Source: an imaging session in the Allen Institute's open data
# Inhibition between the flashes: an hour with new pictures in mouse visual cortex

A picture flashed for a quarter of a second seems a brief event for the visual cortex. For the inhibitory neurons in this mouse, its effect carried on while the screen was blank. Each flash evoked a short pulse of calcium, but the pulses rode on a floor whose height depended on which picture was being repeated. Two of the eight pictures held that floor so low that the population, at the peak of its response to them, barely reached the level it kept between flashes of the others.

The blank screen also had cells of its own. About a quarter of the neurons, concentrated near the cortical surface, grew more active when a flash failed to come. Their climb more than doubled during the first half hour with the pictures. Inhibitory activity here thus depended on the flash, on the gap after it, and on the last tens of minutes.

## The circuit and the experiment

Cortical inhibitory neurons divide their work. As is known from other studies, parvalbumin cells restrain the cell bodies of excitatory neurons, and somatostatin cells restrain their dendrites. VIP cells mainly inhibit other inhibitory cells. The neurogliaform cells of layer 1, just under the surface, deliver slow inhibition to the topmost dendrites. In this mouse, an adult female, all these classes could make the calcium indicator jGCaMP8s. The recording does not say which cell belongs to which, so every class name below is an inference.

The sample is 425 cell bodies in primary visual cortex, imaged about nine times a second at eight depths from 30 to 294 µm, spanning layer 1 and layer 2/3. Activity is given as the percentage rise of fluorescence above baseline (ΔF/F), and differences as percentage points.

The mouse saw a natural picture for 0.25 s, then grey for 0.5 s, over and over. It earned water by licking when the picture changed. About one flash in 24 was omitted, never just before a change. In this protocol, the session introduces eight pictures that were not used in training. Five minutes of grey screen preceded the hour-long task, and five more followed it, before a short film played ten times.

This mouse worked for 40 minutes, licking to 142 of 168 changes, and then ignored all the remaining 114. It kept running in vigorous bursts, averaging 39 cm/s before it quit and 36 cm/s afterwards. The last 20 minutes therefore show the same circuit in an active animal that no longer answers.

Activity rose at each flash in 392 cells (92%) and fell in 11. Some cells rose even when the flash was left out, so the share clearly driven by the picture was nearer 70%. Responses began just after picture onset and typically reached half height in about 0.1 s.

## 1. Each picture sets a floor of inhibitory activity

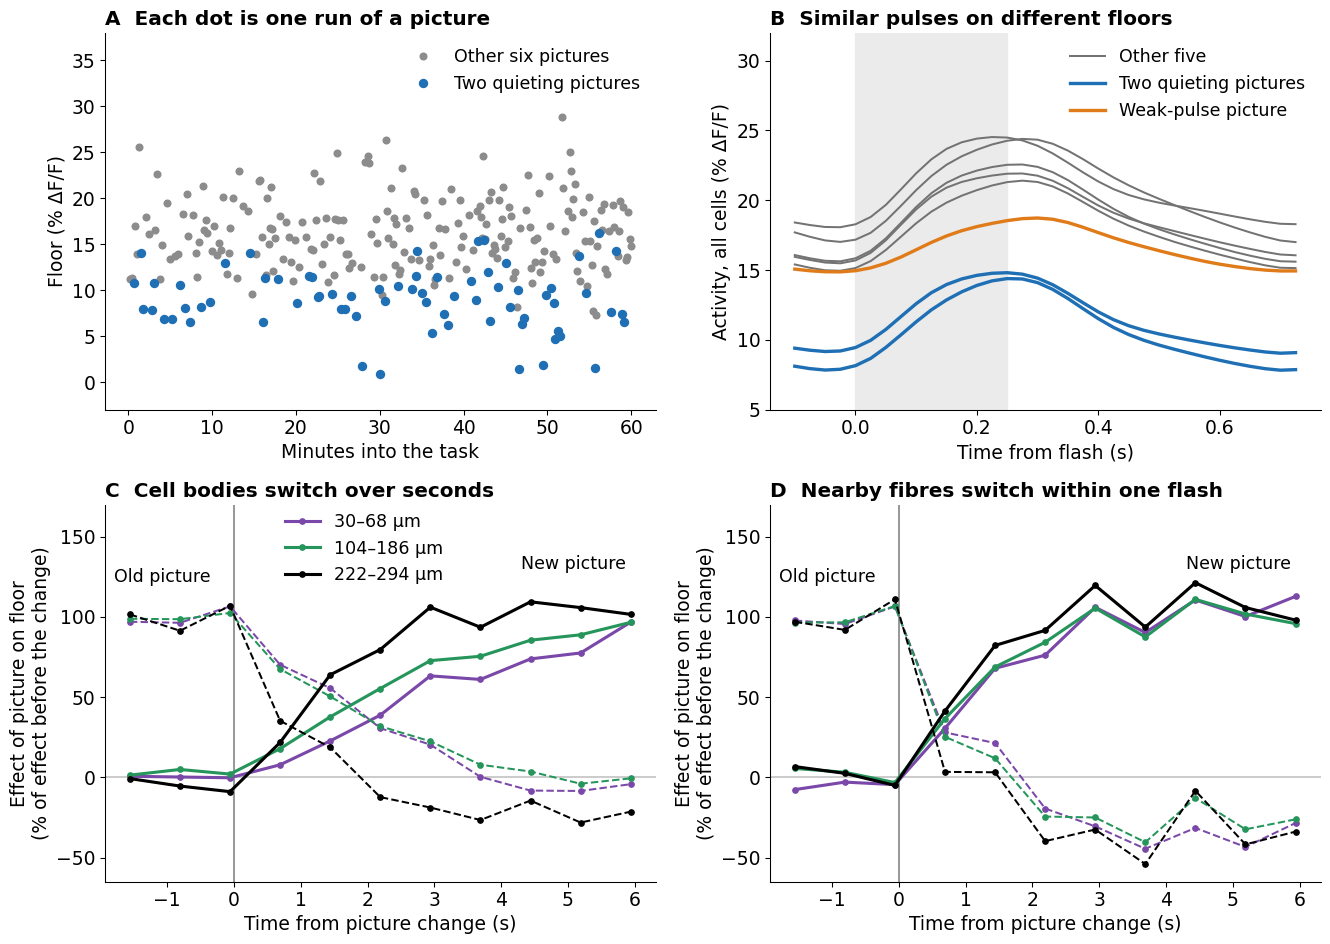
The floor is the activity just before a flash, once a picture has been repeating for at least three seconds. It averaged 9.0% under two "quieting" pictures and 15.9% under the other six (panel A, with slow drift removed). The pulses on top were almost equal, at 4.5 and 4.7 points. A third picture did the reverse, evoking a weak pulse of 2.7 points from a nearly ordinary floor (panel B). The pictures therefore differed more in the floor than in the pulse.

Cells had preferences of their own, but 86% had a lower floor under the quieting pair. The eight floors were much the same in the two halves of the hour (correlation 0.93). Picture identity explained about 35% of the variation in the population floor that running, licking and slow trends left unexplained.

Running does not account for this. The mouse ran slightly faster under the quieting pictures, which should have raised the floor, and the difference persisted when it stood still. The surrounding mesh of inhibitory fibres showed the same effect, but in cell bodies it was more than twice as large. Firing, as estimated from the calcium signal, was about a third lower under the quieting pair, both during the flash and in the gap.

In cell bodies the floor moved slowly, and more slowly near the surface (panel C). After a change, the new picture's influence overtook the old one's in 0.9 s at 222–294 µm, in 1.8 s at 104–186 µm and in 2.1 s at 30–68 µm. Each estimate is uncertain by 0.3 to 0.6 s. At the end of an omission, more than a second after the picture was last seen, about 60% of the floor difference remained.

Much of this slowness probably belongs to calcium rather than to firing. In the fibres, the new picture took over within one flash and its gap, at 0.5 to 0.7 s at every depth (panel D), and the old picture's effect later reversed. Estimated firing also switched within one flash. The floor is thus best read as a running total of recent firing, held by cell bodies that clear calcium slowly.

Why the pictures differ is a guess. Some may drive the local excitatory network harder and for longer into the gap, while others recruit slow inhibition that holds the interneurons down. Pictures might also alter pupil size or arousal, neither of which was measured here.

## 2. Cells that ramp during an omission come to prefer an empty screen

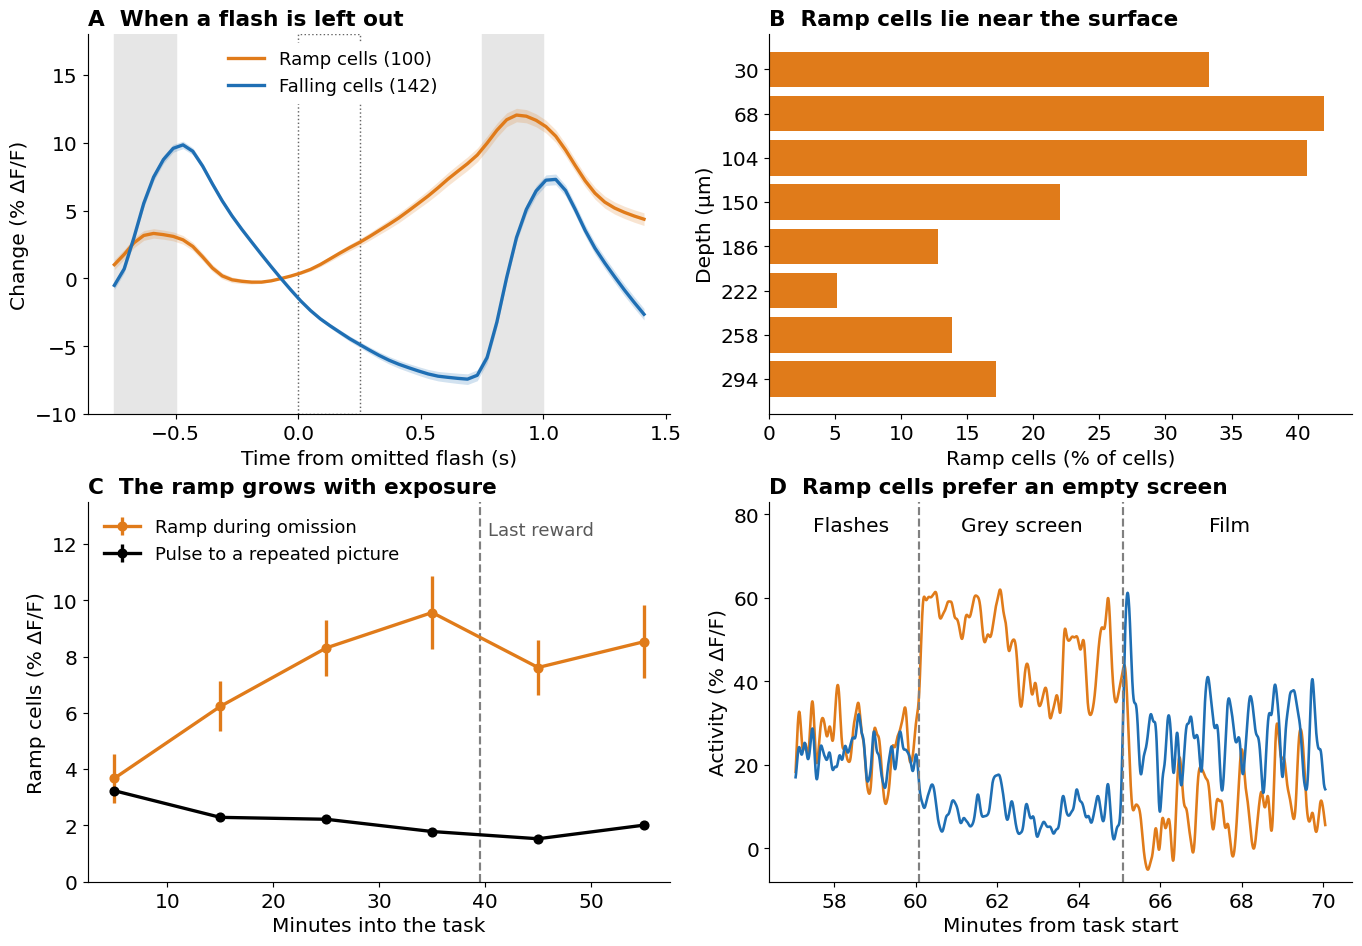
When a flash was omitted, 100 cells (24%) climbed steadily until the next picture arrived, while 142 (33%) kept falling (panel A). The two groups are the ends of a continuum, and the fall partly reflects fading calcium. A cell's behaviour on odd-numbered omissions predicted its behaviour on even-numbered ones (correlation 0.96). Ramp cells made up 39% of the cells at 30–104 µm but only 13% at 186–294 µm (panel B).

Such a ramp could be read as surprise at a missing picture. Two observations argue against that. The climb began slightly before the picture was due and passed smoothly through that moment. And when the flashes ended for good, the ramp cells rose from 23% to 59% and were still at 43% five minutes later, long after any flash could have been expected (panel D). Running speed was similar on either side of that step. The film then pushed them down to 10% and lifted the falling cells.

Across all cells, the size of the omission ramp predicted the rise on the lasting grey screen (rank correlation 0.72) and the drop from grey screen to film (0.80). The ramp thus looks like the first second of a sustained response to blankness. Before the task, however, ramp cells showed no clear preference for grey. They averaged 14% over those five minutes and 17% over the first five minutes of flashes. Their strong response to the final grey screen may therefore be an after-effect of the hour of pictures.

Other work fits a response to blankness. VIP cells favour weak visual contrast and trade inhibition with somatostatin cells (eLife 2020, PMC7591255). Electrical recordings in this task show firing that ramps straight through the omitted flash (Science Advances 2025, PMC12094227). The probable mechanism is release from inhibition that pictures recruit. Many ramp cells are probably VIP cells, although their abundance at 30 and 68 µm suggests that other layer 1 types take part.

## 3. The ramp grows within the first half hour

The ramp averaged 3.7 points in the first ten minutes and 9.0 points in minutes 20 to 40 (panel C above). It grew in 87 of the 100 ramp cells, and stayed high, at 7.9 points, after the mouse quit. Meanwhile the same cells' pulse to a repeated picture shrank from 3.2 to 2.0 points. Across the whole population the pulse shrank by about a fifth, and the other cells fell less during omissions than they had at first.

A change in focus would scale ramp and pulse in the same direction, yet they moved oppositely. The ramp also doubled in the 44 ramp cells with the steadiest resting brightness. Allowing for running, licking, picture identity and the preceding pulse left a growth of 5.6 ± 1.2 points (standard error). Cells chosen only for their preference for the final grey screen showed it too, going from 0.8 to 6.9 points.

At first a flash truly lifted the ramp cells, which rose by about 3 points with it and 1 point over the same interval without it. By minutes 20 to 40 they rose by about 2 points with the flash and nearly 3 without. A repeated picture then added little to the climb already under way, and soon cut it short.

In separate sessions of this task, VIP cells are known to be driven by novel pictures, but suppressed by familiar ones and to ramp in their absence (eLife 2020, PMC7043888). Part of that conversion may take only tens of minutes, perhaps as an extra drive from novel pictures fades, along with the inhibition that lingers after it. But the session has no familiar pictures for comparison, and the electrical recordings cited above found steeper ramps when the omitted picture was novel. A gradual change of arousal, or adaptation to an hour of flashing, could give the same result.

## 4. The pulse adapts quickly, whether or not the mouse is working

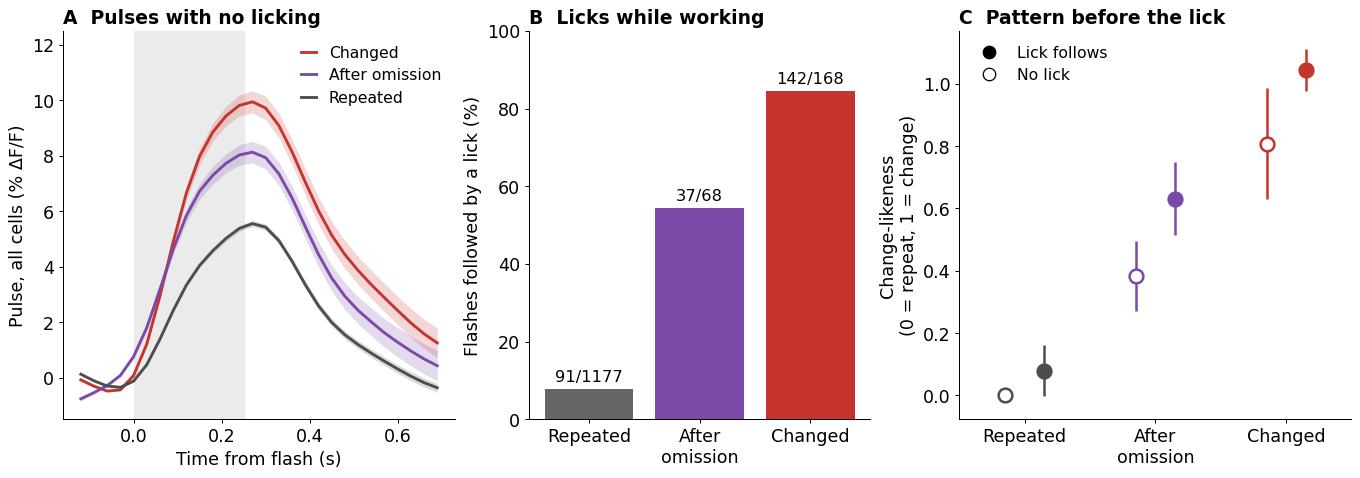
The last 20 minutes reveal adaptation with no reward and almost no licking. A changed picture evoked a pulse of 8.2 points (panel A). Its second showing evoked 4.8 points, and later showings about 4.3. The fading tail of the first pulse makes the second look somewhat smaller than it is, but most of the adaptation was complete after one flash. Half the cells (214) responded reliably more to a change than to a repeat, and only two responded less.

A change added about 3.5 points in both the shallowest and the deepest cells. Because superficial cells responded weakly to repeats, this made their pulse 2.4 times larger at 30–68 µm, against 1.6 times at 222–294 µm.

Quitting left this signal intact. In the ten minutes before its last reward, the mouse licked to 37 of 51 changes. In the next ten minutes it licked to none of 55. The pulse to a change was 8.1 points in both periods.

The likely source is picture-specific adaptation in the excitatory pathways that feed these cells, so that a new picture arrives through rested synapses. The decision to stop answering was probably made elsewhere, although these data say nothing about the excitatory cells next door.

## 5. A longer gap misleads the mouse, most often when the pulse resembles a change

If adaptation is the circuit's memory of the last picture, a longer gap should make an old picture look new. The mouse behaved as if it did. While it was working, it licked to 54% of the unchanged pictures that followed an omission, against 8% of ordinary repeats (panel B). It almost never licked during the omission itself (2 of 58). The mistaken licks came 0.58 s after the picture returned, much like correct licks at 0.56 s.

The cells gave a less clear answer. They rose by 6.8 points at the returning picture, about two-thirds of the way from a repeat to a true change. But activity was already climbing when that picture arrived (panel A), whereas an ordinary repeat lands on the tail of the last pulse. With those trends allowed for, both added 5 to 6 points, against about 9 for a change. The gap thus left the population more active, without clear evidence that adaptation had worn off.

The population pattern in the first quarter second, before the lick, can be placed on a scale where a repeat is 0 and a change is 1. The scale rests on the pattern that distinguished changes after the mouse had quit. Returning pictures scored 0.63 when the mouse went on to lick and 0.38 when it did not (panel C; 37 and 31 cases). The earlier trend inflates both scores, but their difference, with a standard error of about 0.1, survived allowance for that trend, picture identity, time and prior speed. The mouse begins braking within this window, however, so an early movement signal cannot be excluded.

Other errors looked different. False licks to ordinary repeats followed a score of only 0.08, and missed changes still scored 0.81, against 1.04 for detected ones. A change-like pulse in these cells was therefore neither needed for a lick nor enough to produce one.

A model built on synaptic depression reproduces the tendency of mice to lick after omissions (PLoS Computational Biology 2021, PMC8480767). The trial-to-trial link seen here fits that idea, but it does not show that these interneurons cause the lick.

## 6. Running lifts nearly every cell, and the rise starts before the wheel

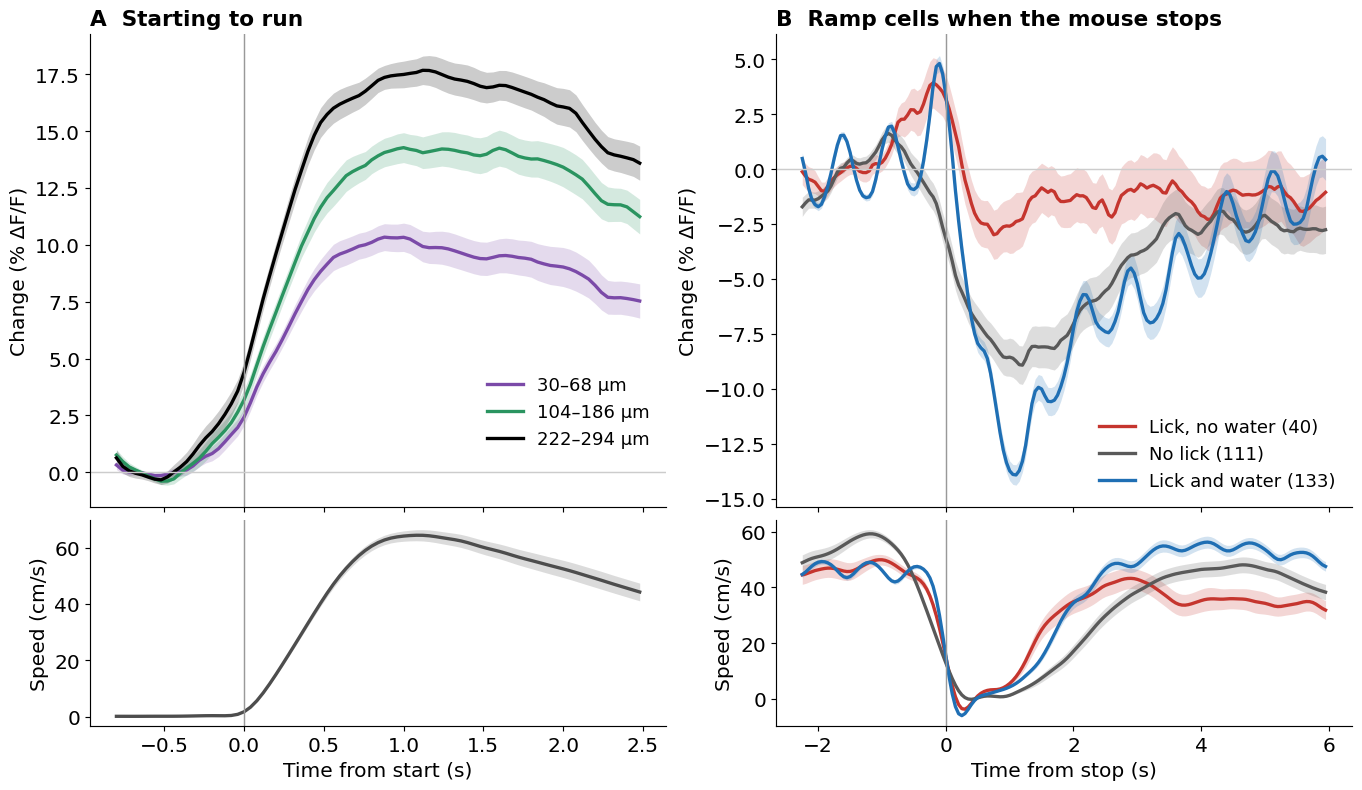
Across 96 running starts without licking, nearly all after the mouse had quit, 396 cells (93%) rose reliably and only four fell. The average rise was 14 points, about three times the pulse to a repeated picture. The middle 80% of cells gained between 5 and 25 points. The effect grew with depth, from 10 points at 30–68 µm to 17 at 222–294 µm (panel A). The flash pulse grew similarly, from about 3 points to 6, so this gradient is not special to running.

About a quarter of the rise was present when the wheel began to turn. Activity reached half height at 0.2 s, and speed at 0.4 s. Running mainly raised the floor, from 9% to 19%, while the pulse grew from 3.2 to 4.3 points. On the grey screen, starts produced only about half the rise seen among flashes.

The lead over the wheel suggests an internal movement or arousal signal, though postural adjustments could also come first. The dependence on the screen suggests that part of the rise is amplified visual drive, and argues against a pure artefact of brain movement. It agrees with the report that running recruits VIP, somatostatin and parvalbumin cells together during visual stimulation (eLife 2016, PMC5030095).

## 7. Drinking quiets the ramp cells

The mouse stopped to drink, and most of the inhibitory population fell with it. About a second into a rewarded stop, 337 cells were reliably down and seven were up. Stopping may explain much of this, since stops without any licking, nearly all made after the mouse had quit, lowered a similar number of cells.

The ramp cells distinguished between stops more than other cells did (panel B). They fell by 12 points when the mouse licked and got water, by 8 when it merely stopped, and by only 2 when it licked and got nothing. Most fruitless licks brought only a brief halt, so these figures use the longer ones, in which the wheel slowed much as it did for water. Three seconds after a rewarded stop the mouse was back at full speed, yet ramp cells were still 6 points down, while the falling cells were 2 to 3 points above their starting level. Ignored picture changes caused almost no dip.

This is unexpected if the ramp cells are mostly VIP cells, because reward activates most VIP cells across the cortex during early learning of an auditory task (eLife 2022, PMC9683790). Reward here was well practised and predictable. A guess is that ramp cells follow an alert, waiting state, which drinking ends. Rewarded stops also involved more licks, typically ten against three, so water and the act of drinking cannot be separated.

## What this session adds

In this animal, the upper inhibitory network was not uniform in depth. Near the surface, cells more often ramped on a blank screen, responded weakly to repeated pictures, and held their calcium signal longer. Deeper cells responded more strongly to both flashes and running. These gradients probably reflect a changing mixture of cell classes, which may differ in calcium handling as well as in firing.

All of this comes from one patch of cortex in one mouse, and calcium is an indirect measure of firing and of inhibition delivered. The tissue also drifted. About a quarter of the cells changed their resting brightness more than 1.5-fold during the task, so slow shifts around the time the mouse quit are not evidence for cells that signal motivation. The findings above rest mainly on differences that unfold within seconds. The one that most needs repeating is the growth of the ramp, with familiar and new pictures mixed in the same hour.

